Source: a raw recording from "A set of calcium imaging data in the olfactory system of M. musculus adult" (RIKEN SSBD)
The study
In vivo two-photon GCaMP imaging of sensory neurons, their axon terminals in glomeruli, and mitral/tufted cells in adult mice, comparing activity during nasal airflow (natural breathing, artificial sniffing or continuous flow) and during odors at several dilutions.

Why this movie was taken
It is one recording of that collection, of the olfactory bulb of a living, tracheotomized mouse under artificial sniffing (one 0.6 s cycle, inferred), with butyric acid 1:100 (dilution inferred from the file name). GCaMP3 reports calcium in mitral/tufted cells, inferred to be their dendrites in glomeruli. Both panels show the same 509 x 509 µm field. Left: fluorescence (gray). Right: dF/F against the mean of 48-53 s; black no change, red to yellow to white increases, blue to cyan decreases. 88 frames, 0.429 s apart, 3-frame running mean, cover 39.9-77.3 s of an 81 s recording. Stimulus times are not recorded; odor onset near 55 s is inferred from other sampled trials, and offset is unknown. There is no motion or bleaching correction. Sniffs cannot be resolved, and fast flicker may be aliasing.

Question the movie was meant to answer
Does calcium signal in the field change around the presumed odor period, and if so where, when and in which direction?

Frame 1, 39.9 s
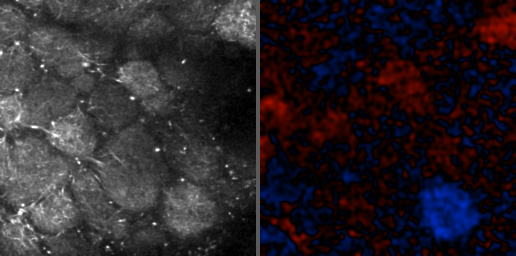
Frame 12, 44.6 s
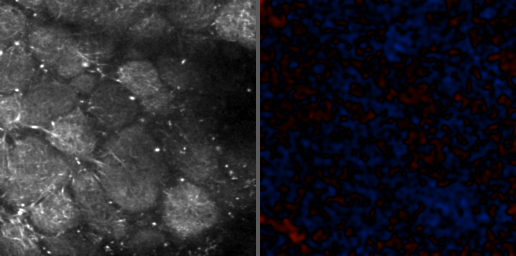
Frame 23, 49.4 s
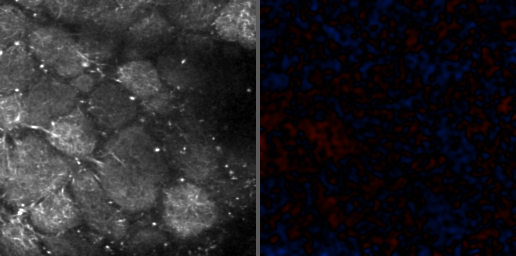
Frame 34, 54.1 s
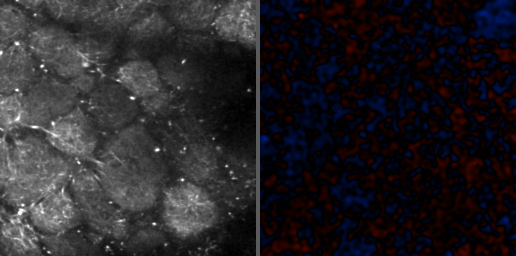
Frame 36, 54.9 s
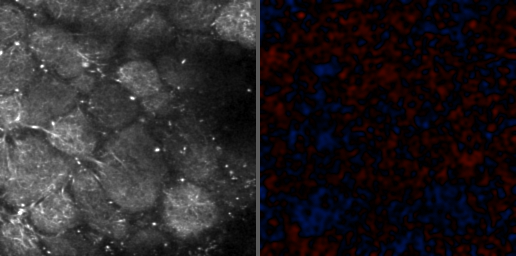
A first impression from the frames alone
The airflow-driven glomeruli are largely the ones that end up suppressed. The notes list five units with the pre-odor sniff beat. In the frames each later falls below reference at some stage: the fibre-rich corner at once, the sparse-side upper corner slowly, the upper-middle unit after the odor, the trunk-entered unit late, and the radiating-fibre unit weakly. The leaders barely took part in the beat; the leading glomerulus is only weakly low afterward. Several of the suppressed units are also brighter at rest, which could mean higher tonic calcium. Odor suppression may thus be mainly a loss of airflow-evoked drive, a cancellation of one input by another (inference). That airflow alone can drive some sensory neurons is known. The elongated unit is a possible exception.

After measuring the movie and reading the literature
Odor-dimmed glomeruli often pulsed with sniffs, not always
In one patch of mouse olfactory bulb, 8 of 12 glomeruli that clearly pulsed with each artificial sniff, and 3 of 15 that did not, dimmed by a tenth or more during or after butyric acid, and the pulse shrank when they dimmed, though what causes this is untested.

First, what speaks against the finding. The decisive tests, airflow off and imaging of sensory terminals, cannot be run here. One of the five named units, the radiating-fibre glomerulus, beats strongly (16%) and is not suppressed on window averages. The elongated unit and two dim units beat weakly and are suppressed. The association changes with the set of units chosen and is absent (rho -0.25, p 0.2) for post-odor change over all units.

What is seen. Under artificial sniffing, a set of mitral/tufted glomeruli pulses before odor. The camera is too slow to show sniffs directly, but a 0.6 s cycle must appear at 0.66 Hz, and the pre-odor spectrum peaks there, with a sharply glomerular map. Of 12 units with a beat of 7% or more, 8 later fall by at least 10%; of 15 with less, 3 do. Over 27 units rho is about -0.42 (p 0.03), with leave-one-out p up to 0.07. Three repeats of the same field and odor agree, which shows reproducibility in one field only.

Does the rhythm go when the glomerulus dims? In absolute size, in 7 of 7 unit-epochs tested, to between 0.24 and 0.78 of its former amplitude. Across 12 rhythmic units, absolute beat tracks mean change (rho 0.85 in odor, 0.83 just after). Yet it also shrinks in units that are not dim, such as the lower-left one (about 0.70 at +22%), and relative to current fluorescence the link is weaker and not significant after odor. My earlier idea that post-odor dimming spares the rhythm fails in matched windows and is withdrawn. A synthetic sniff added to real traces is recovered evenly, so windowing and averaging did not create the loss.

What is untested is the cause. Loss of airflow drive, inhibition of the same cells, and the shallower response of the indicator at low calcium all predict a smaller beat in a dim glomerulus. A simpler reason for the association is that only active glomeruli can be seen to fall; a published artificial-inhalation study says detection depends on baseline activity (PMC6597857).

The nearest opened paper, PMC8059884, already pairs mitral/tufted suppression with reduced glutamate. The probable source paper could not be opened; a citing paper credits it with glomerulus-specific sniff oscillations. What remains as new is a per-glomerulus comparison in one field. Verdict: real rhythm, loose link to suppression, mechanism only partly supported.

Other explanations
A. Reduced afferent (airflow) drive, by receptor-level antagonism or adaptation: about 30% as main cause. For: mean and beat fall together; MT suppression nearly always paired with less glutamate (PMC8059884). Against: radiating-fibre unit spared; sparse-side corner first rises then falls slowly; input not imaged.
B. Lateral or feedforward inhibition: about 35%. For: suppression scales with excitation across fields (PMC11908152); fibre-rich corner falls within one or two frames of neighbours' rise. Against: must be selective.
C. Floor/detectability makes the beat-suppression link: about 60% as contributor, compatible with A and B.
D. Indicator nonlinearity: GCaMP3 responds less steeply at low calcium (established knowledge), so any dip can shrink the beat without selective loss of the rhythmic input. Not excluded, and it could explain relative as well as absolute loss; about 35% as contributor. It does not explain shrinkage in units at or above baseline.
E. Sniff-phase smearing or waveform change in odor: about 15%; 12-frame windows still show loss.
F. Aliasing, filtering or motion: under 5% for beat map and large dips.
G. Rhythm reflects trace odor in the air rather than mechanical airflow: cannot tell.

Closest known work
NEAREST OPENED: PMC8059884 (passages): glutamate and calcium in the same mouse MT glomeruli; suppression nearly always paired with reduced glutamate, attributed to reduced excitatory drive. Same: suppression as loss of ongoing drive, and with direct evidence about input that this movie lacks. Different: passages read do not rank glomeruli by pre-odor sniff beat. What is left as new: only that per-glomerulus comparison, in one field.
PMC6597857 (passages): artificial inhalation; clean-air responses; suppression detection depends on baseline activity. Differs: 0.25 Hz, single cells.
PMC8578712 (passages): MT suppression survives GABA-B block and disappears with APV+NBQX; no beat analysis in passages read.
PMC11908152 (passages): suppression scales with excitation; lateral-inhibition model.
PMC7335155 (passages): odor-mixture antagonism in sensory neurons, not airflow.
PMC3610170 (passages): sniff-locked MT glomerular signals, attributed to airflow.
PMC12506969 (passages): airflow sensing and bulb inhibition.
PMC5179112 (passages): respiration-coupled MT activity.
Not opened: PMC6596515 (unavailable), Iwata 2017, Economo 2016, Inagaki 2020.

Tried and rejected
Two-kinds-of-suppression claim: withdrawn after matched windows and absolute amplitudes. Restricting to 9 units outside the suppressed trio: retention link weakens during odor (absolute rho 0.65, p 0.06; relative 0.55, p 0.13), so part of it rests on those three. Brightness as the sole explanation: it predicts beat, not suppression. Excerpting and averaging: a synthetic 15% sniff passed through the 3-frame mean and added to real traces changes amplitude by 14.8-15.9% in every window, so the measuring windows and running mean do not produce the loss. That test assumes a constant sniff and cannot test indicator nonlinearity or a true phase change. Gamma was inverted; black level is unknown, which affects relative values and very dim units. Drift at most 0.35 px, no duplicate frames, 0.1% saturated pixels, masked in ROIs. Peak-frequency search after gain division hit its range edge and was discarded.

